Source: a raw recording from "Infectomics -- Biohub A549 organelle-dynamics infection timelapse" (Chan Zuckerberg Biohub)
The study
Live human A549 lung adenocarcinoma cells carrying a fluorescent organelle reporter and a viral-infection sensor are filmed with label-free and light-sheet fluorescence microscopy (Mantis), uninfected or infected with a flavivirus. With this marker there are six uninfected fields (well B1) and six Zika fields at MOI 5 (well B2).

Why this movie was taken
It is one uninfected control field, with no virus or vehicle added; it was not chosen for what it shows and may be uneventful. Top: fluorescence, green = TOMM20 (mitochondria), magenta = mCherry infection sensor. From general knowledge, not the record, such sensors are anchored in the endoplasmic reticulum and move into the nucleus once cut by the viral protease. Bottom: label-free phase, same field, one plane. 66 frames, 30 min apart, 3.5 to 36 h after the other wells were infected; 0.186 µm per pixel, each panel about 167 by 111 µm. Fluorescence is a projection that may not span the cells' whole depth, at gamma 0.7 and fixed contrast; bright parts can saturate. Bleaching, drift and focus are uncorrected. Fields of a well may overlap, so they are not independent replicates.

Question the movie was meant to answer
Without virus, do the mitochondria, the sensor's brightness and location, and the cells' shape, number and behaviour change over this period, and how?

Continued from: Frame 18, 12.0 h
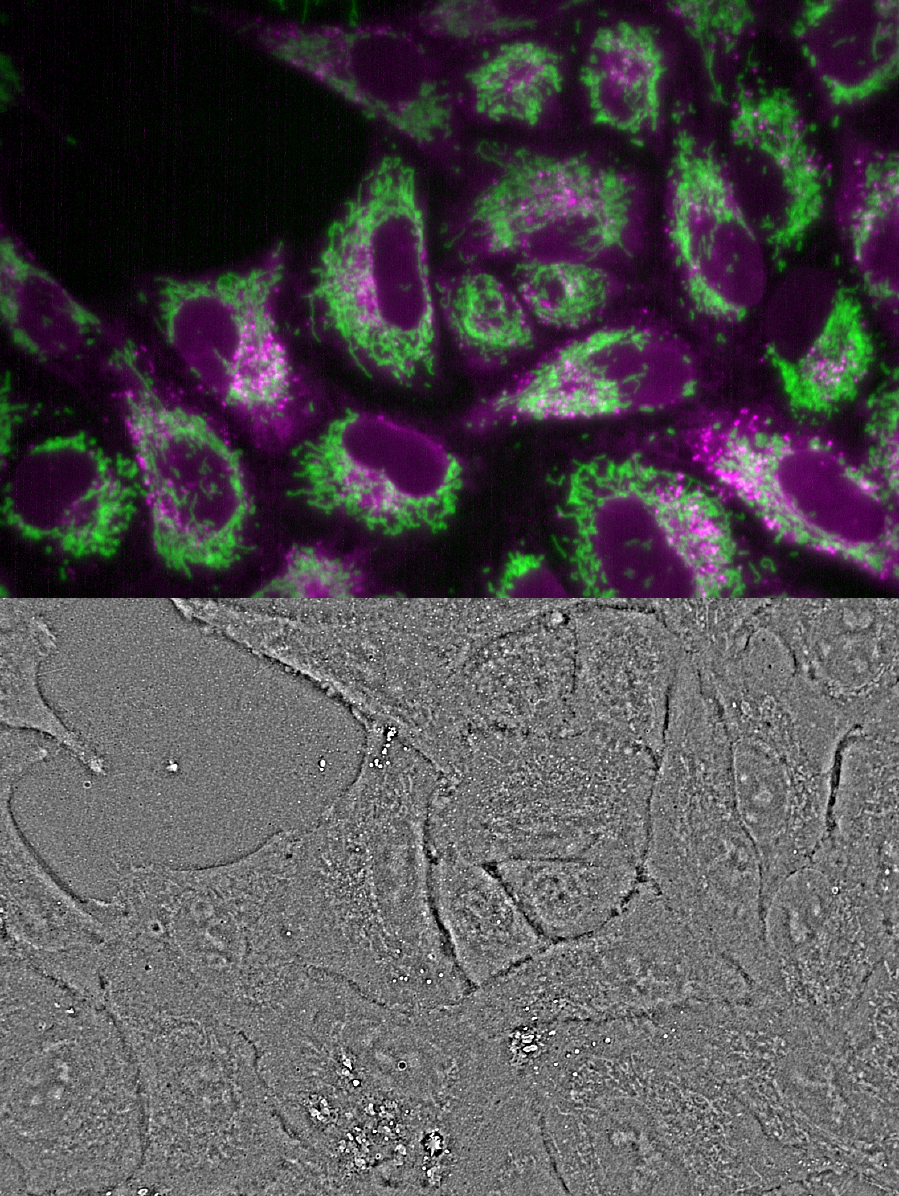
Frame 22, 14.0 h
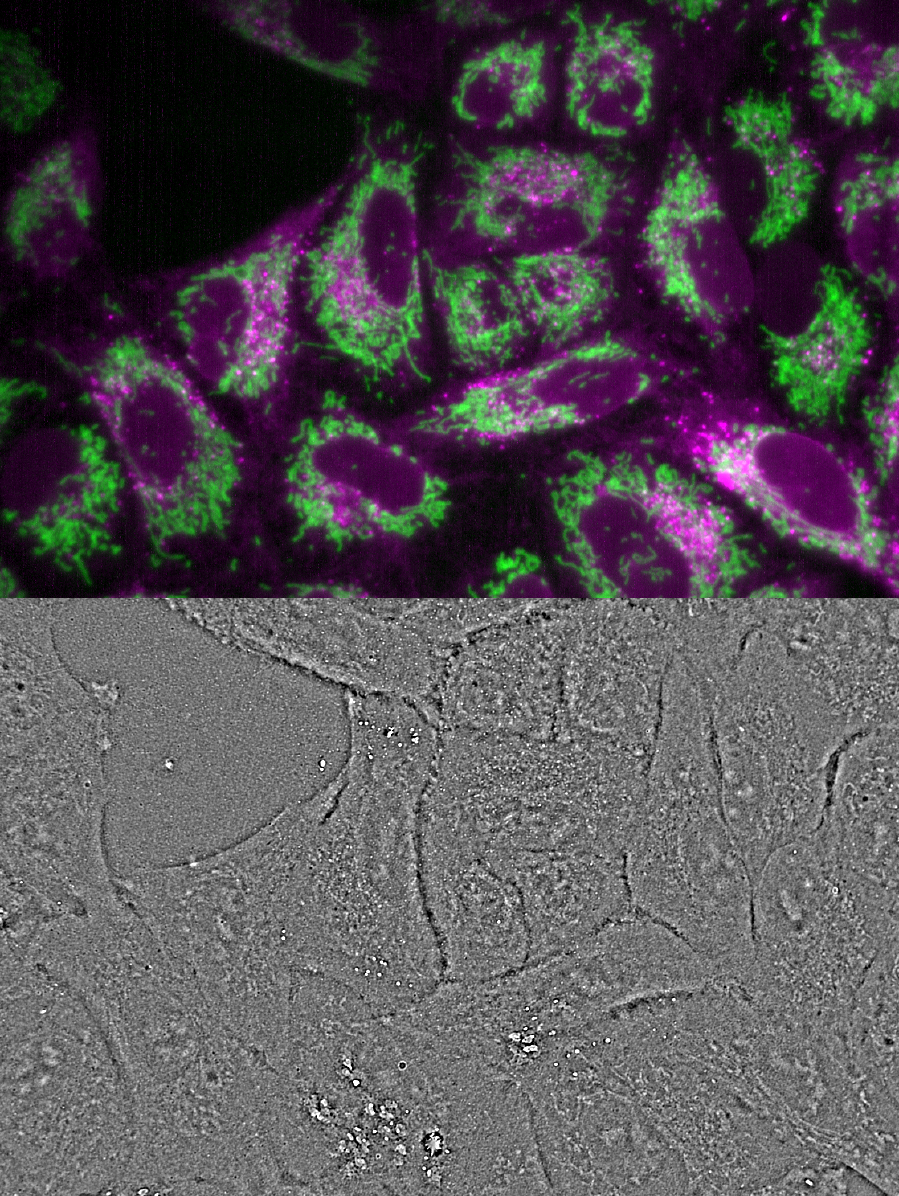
The two newest daughter pairs spend this interval growing back into interphase shape, and no cell visibly rounds or divides. The lower sisters flatten, their strong phase borders thin, and their tight mitochondrial rings open into longer threads that reach outward, presumably as fusion and microtubule transport extend the network. In the upper pair, mitochondria clear from over the nuclei by 13.0 h.

The flat cell above the lower sisters uncovers its nucleus progressively from 12.5 h, so its earlier coverage was rearrangement or respreading, not preparation for mitosis. The bean-shaped nucleus stays elongated and keeps its indentation through 14.0 h, with the puncta cluster lodged in the hollow throughout. A dent held for two hours suggests a standing force, perhaps from a centrosome-centred organelle cluster or the cytoskeleton around it, more than a passing fluctuation.

At the free edge, the pointed protrusion shortens while its cell fills the notch beside it, shrinking the bare area. A cell below sends a sensor-filled, mitochondria-poor protrusion along the margin, again with cytoplasm leading organelles. Nuclear sensor shows no clear rise.

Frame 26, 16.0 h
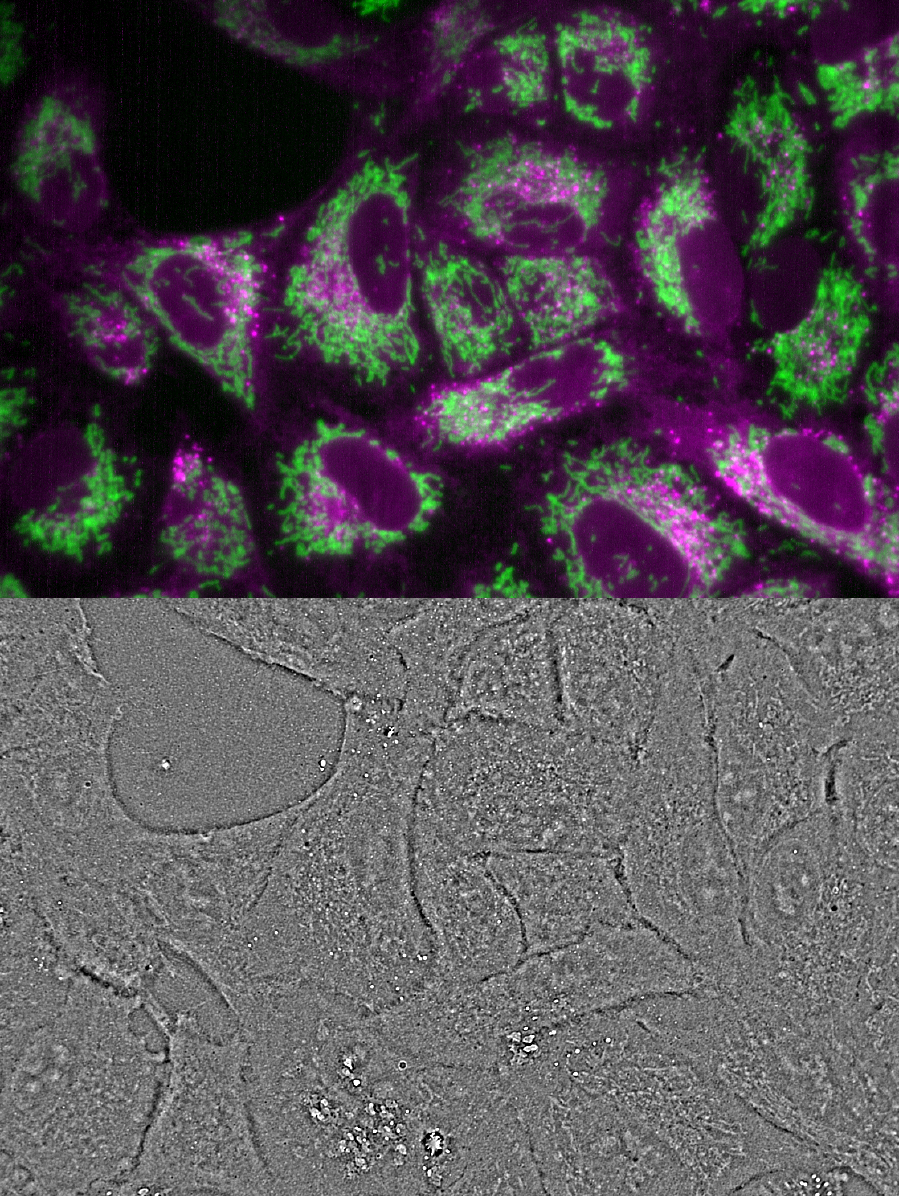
Another flat cell beside the free-edge cells has divided, so the patch is still cycling after the quiet spell. Its sensor puncta draw close around the nucleus by 15.0 h while its mitochondria are still extended, probably reflecting inward traffic before mitosis. At 15.5 h it has contracted away from its neighbours into a thick-bordered spindle shape. Its nuclear sensor haze is gone, and short, dim, scattered mitochondria leave a dark band, probably where chromosomes and spindle exclude them. By 16.0 h there are two daughters, each with mitochondria and puncta, separated by an apparently bare space, unlike earlier pairs that stayed closely apposed. The lower daughter's puncta cluster faces its sister, while the upper one has a group over its middle and a clump on the sister-facing edge, so early after division puncta lie on more than one side, as at 9.0 h.

The neighbouring free-edge cell becomes triangular, sending mitochondria toward the vacated space. The bare area shrinks and its margin becomes a smooth arc, perhaps under actomyosin tension. The bean-shaped nucleus loses most of its dent by 16.0 h, so the deformation is reversible. The earlier lower sisters elongate their networks; nuclear sensor shows no clear rise.

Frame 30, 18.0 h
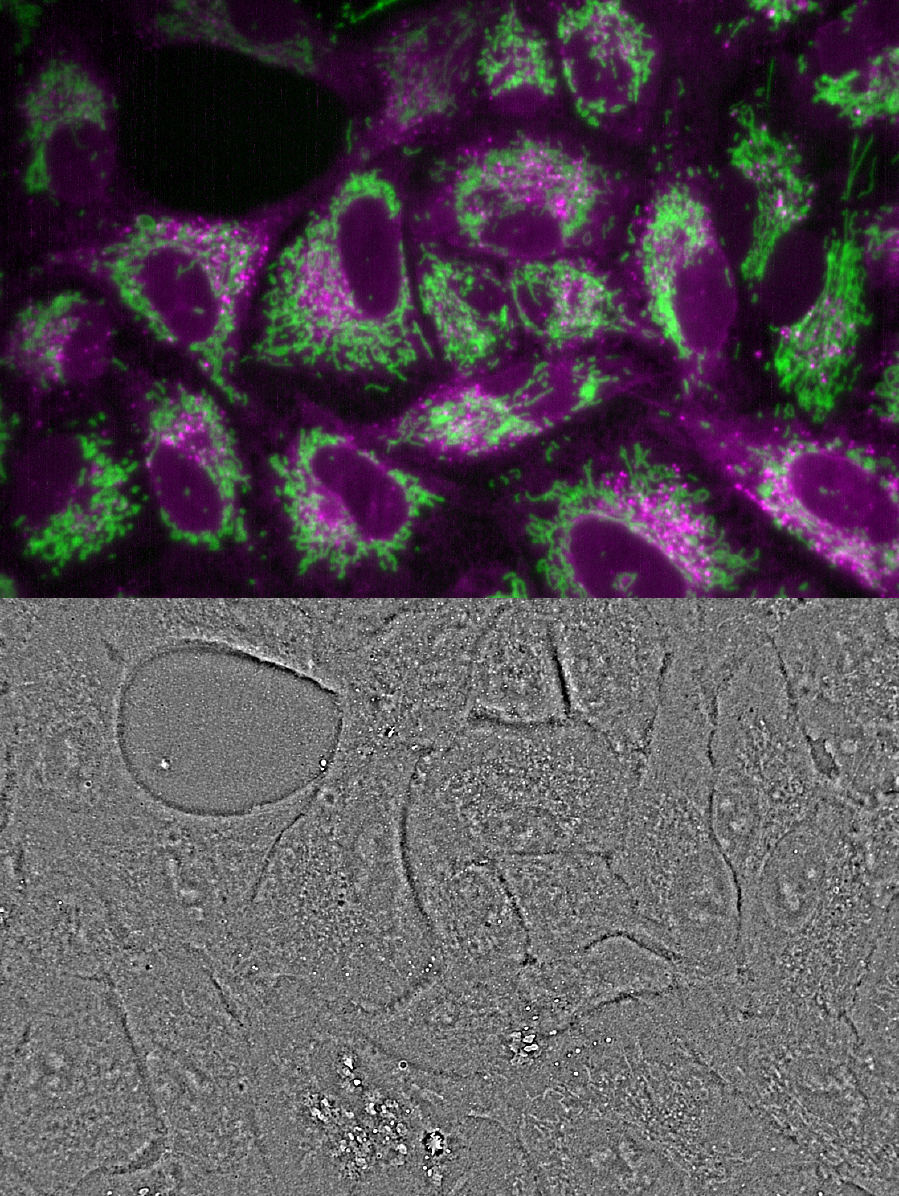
The newest daughters return to interphase and the sheet seals around its bare patch. The space between the sisters is covered by 16.5 h, partly by neighbours, so their apparent separation was brief. The lower sister's nucleus, refilled with sensor haze, enlarges, while its scattered mitochondria become a nearly complete ring by 18.0 h. Its puncta loosen but stay on the sister-facing side; the upper sister's gather on the side away from it by 16.5 h. So the move of puncta to the far side, seen in earlier pairs, is not a general rule.

Cells meet across the open end of the bare area by 17.5 h, leaving an enclosed, shrinking oval, consistent with crawling plus possible tension along its rim. A free-edge cell sends mitochondria into a pointed protrusion at 17.0 h, then withdraws them.

A cell partly in view at the sheet's right margin is rounded at 17.5 h. By 18.0 h the sphere is gone and a flattened border lies in its place, so it probably divided, though only part of it is visible. Beside it, long parallel mitochondria extend by 18.0 h, suggesting microtubule-aligned spreading. No interphase nucleus shows a clear sensor rise.

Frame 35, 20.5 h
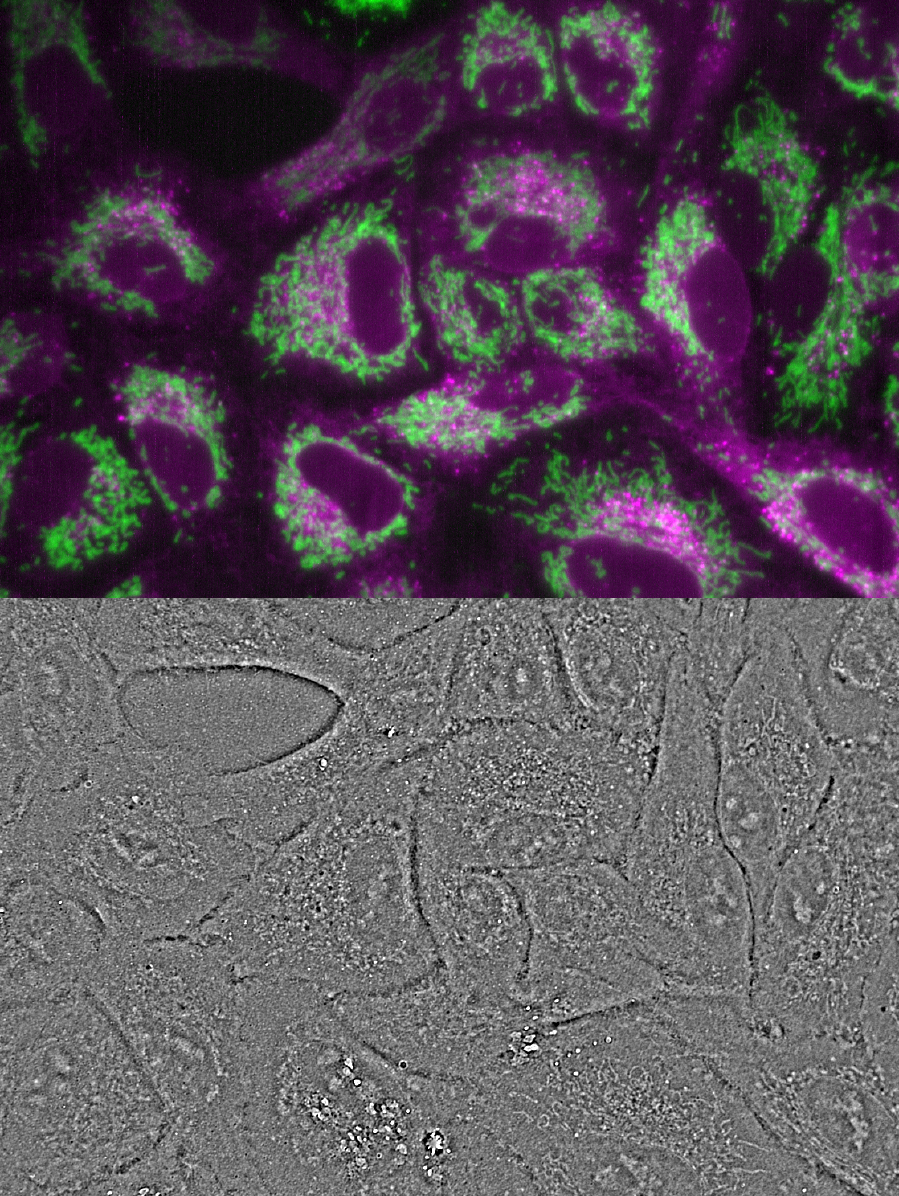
The surrounding cells keep closing the bare patch, faster from one side. Its lower margin advances roughly 7 to 10 µm while the upper one moves about 4 µm, so the oval becomes a narrow lens, and by 20.0 h part of the advancing margin has lost its sharp phase line, as a thin lamellipodium might. The uneven advance fits crawling by individual cells better than uniform contraction of a rim cable, though both margins move and local tension could still help.

The cell below the patch pulls in its mitochondria-filled tail by 19.0 h, probably as rear adhesions release. Its mitochondria then leave the rear of the nucleus and, with the sensor puncta, form a cap facing the gap, suggesting front–rear polarity with organelles ahead of the nucleus. A neighbour elongates into a spindle, wedging along the patch's pointed corner with mitochondria in parallel, presumably on aligned microtubules.

At the right margin, where the rounded cell stood at 17.5 h, a compact cell with sensor puncta and mitochondria ringing a haze-filled nucleus spreads into view by 19.0 h, as a new daughter would. No other cell visibly divides. Elsewhere, tubular perinuclear networks persist, and nuclear sensor shows no clear rise.

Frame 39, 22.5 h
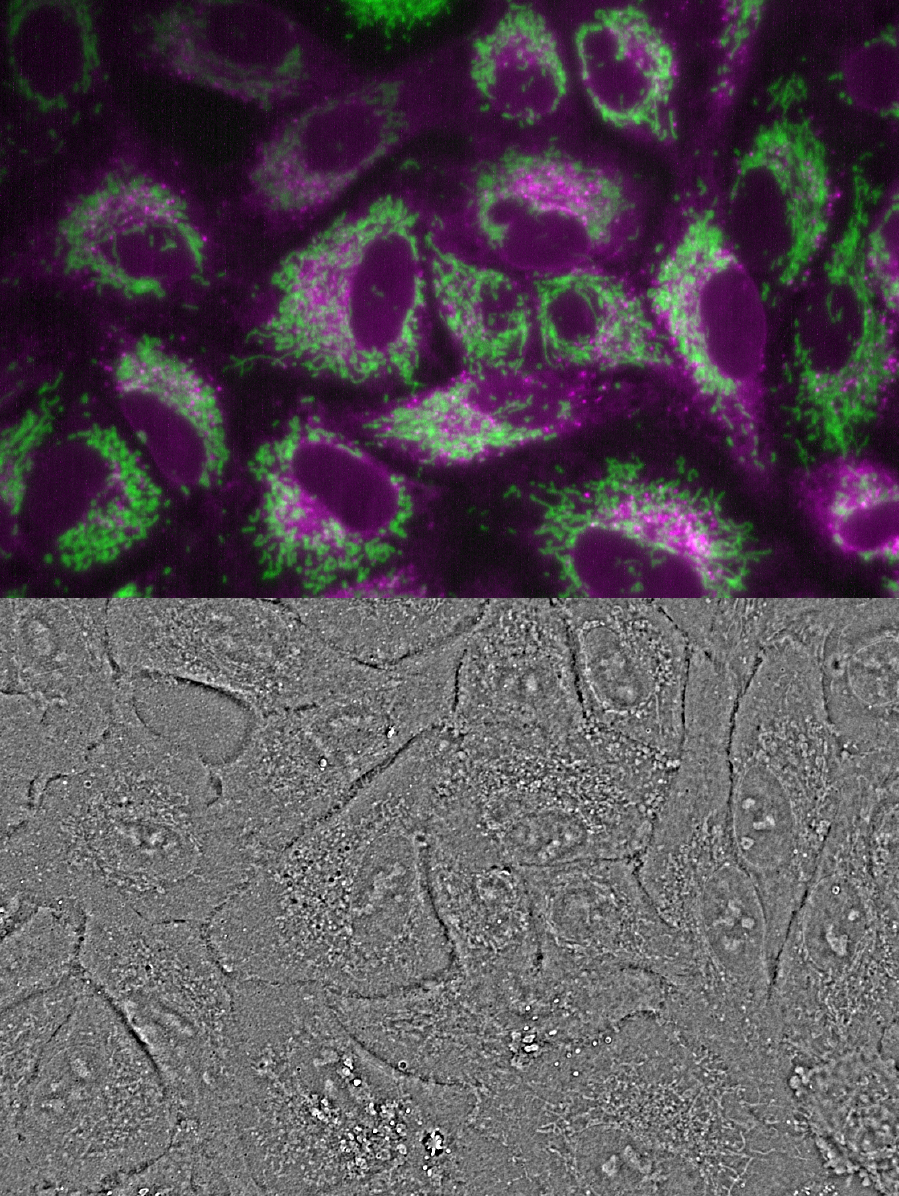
A bright-sensor cell at the sheet's right margin has probably gone through mitosis. It slims its long process by 21.0 h and, by 21.5 h, hangs taut from a thin fibre, with sensor puncta clumped around the nuclear region. At 22.0 h it is compact and heavily blebbed, and at 22.5 h it is small, still rough-surfaced, and has a compact nucleus filled with sensor haze. This resembles a daughter re-forming its nucleus, but any sister lies out of view, so death is not excluded. Its nuclear haze is therefore poor evidence of sensor cleavage.

A neighbour extends a tapered process toward the vacated space, and mitochondrial threads fill it by 22.5 h, probably along microtubules.

The bare patch now closes mainly along its length: its pointed corner recedes roughly 15 µm as the wedging spindle cell broadens and advances, its parallel mitochondria gathering around the nucleus. In one of the small sisters at the sheet's centre, mitochondria clear from over the nucleus into a ring. Interphase nuclear sensor shows no clear rise.

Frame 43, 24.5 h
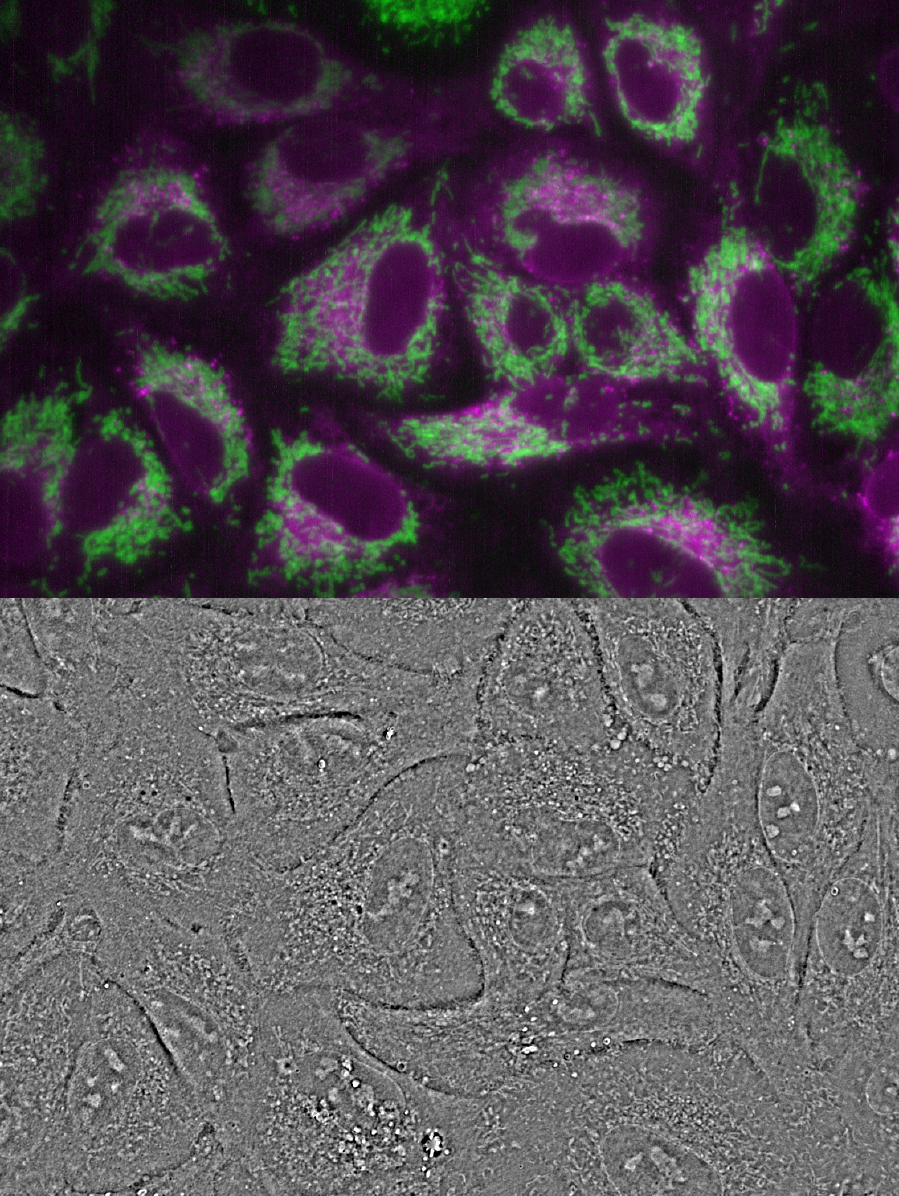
The sheet completes closure: the bare patch shrinks from about 20 µm long to a remnant by 23.5 h, and by 24.0 h cells meet along new borders. The direction of advance changes. The corner held by the wedging cell now stays almost still, while the opposite end moves in by roughly 16 µm and the upper margin descends. The dim-reporter cell above the patch brings its nucleus and mitochondria into this space by 23.0 h, and the wedging cell's dim mitochondria gather along one flank of its nucleus. Several cells thus crawl in by turns, which explains closure better than uniform rim contraction, and it probably ends through contact inhibition and new cell–cell adhesions.

The bright-sensor cell at the sheet's right margin is recovering, which makes death unlikely and strengthens the case for a mitotic daughter. Its surface smooths and flattens by 23.5 h, while its nucleus enlarges and stays filled with sensor haze, without virus. Its neighbour withdraws mitochondria from its upper process by 23.5 h, leaving most below the nucleus.

In the small central sisters, mitochondria complete perinuclear rings. No cell visibly divides, and other interphase nuclei show no clear sensor rise.

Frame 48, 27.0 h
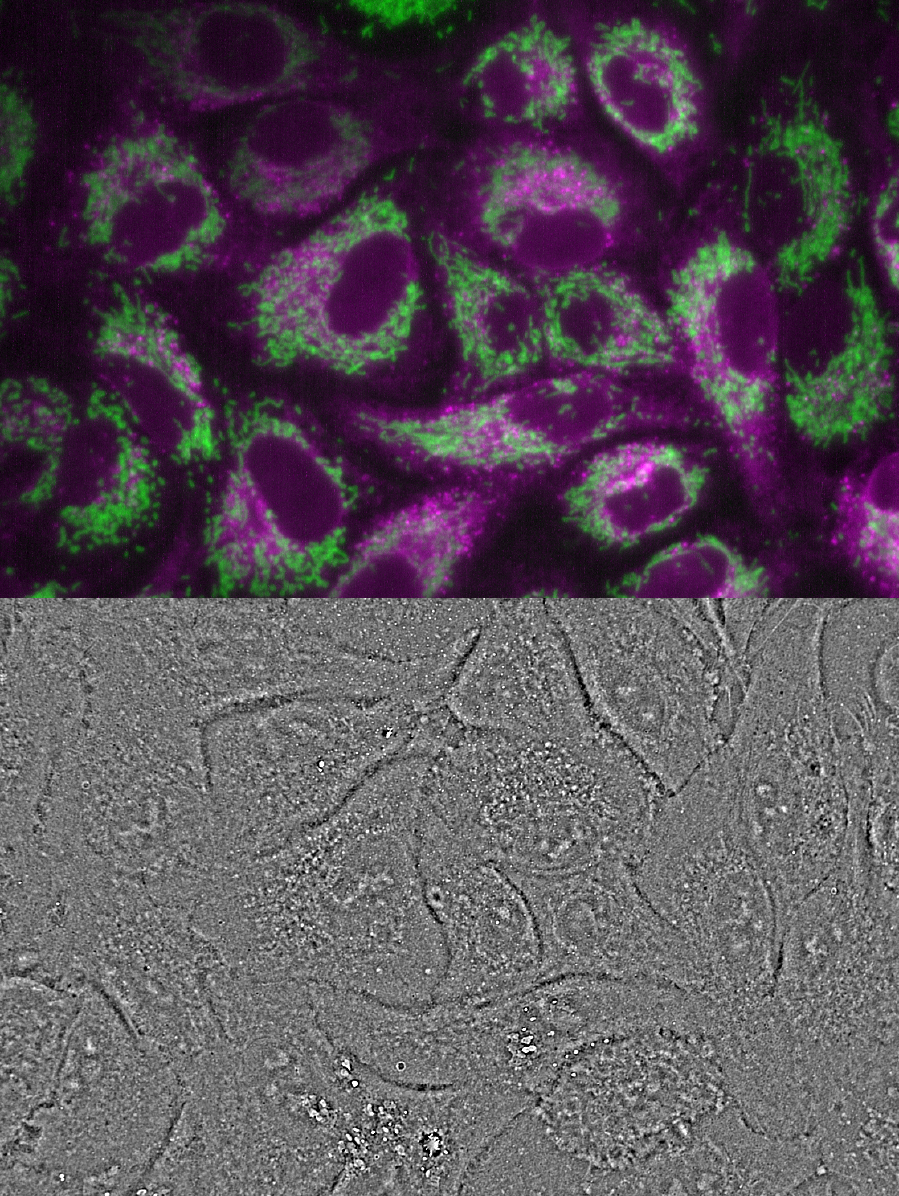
The large flat cell at the sheet's lower margin divides, so the closed sheet is still cycling. It remains flat, with a full mitochondrial network, at 25.0 h. At 25.5 h it is a sphere on retraction fibres, its short mitochondria and sensor puncta surrounding a dark centre without nuclear haze. This fits envelope breakdown, with chromosomes and spindle excluding the organelles.

By 26.0 h two daughters are visible, the upper one with a scalloped, blebby margin. By 26.5 h it has spread considerably and rebuilt a compact, haze-filled nucleus, and its mitochondria lengthen into a ring. Its puncta start near the centre, then pack against the side away from its sister, indenting the nucleus by 27.0 h, probably around the centrosome. In the sister, cut by the field's edge, puncta border the dark centre at 26.0 h; by 26.5 h its visible half has a mitochondrial ring and haze-filled nucleus but no such cluster.

A sensor-rich neighbour extends into view beside them, probably using vacated space. The elongated cell above sends mitochondrial threads over and past its nucleus. At the left margin another cell changes at 27.0 h: its mitochondria are suddenly short and scattered and its border roughens, so it may be entering mitosis. No interphase nucleus shows a clear sensor rise.

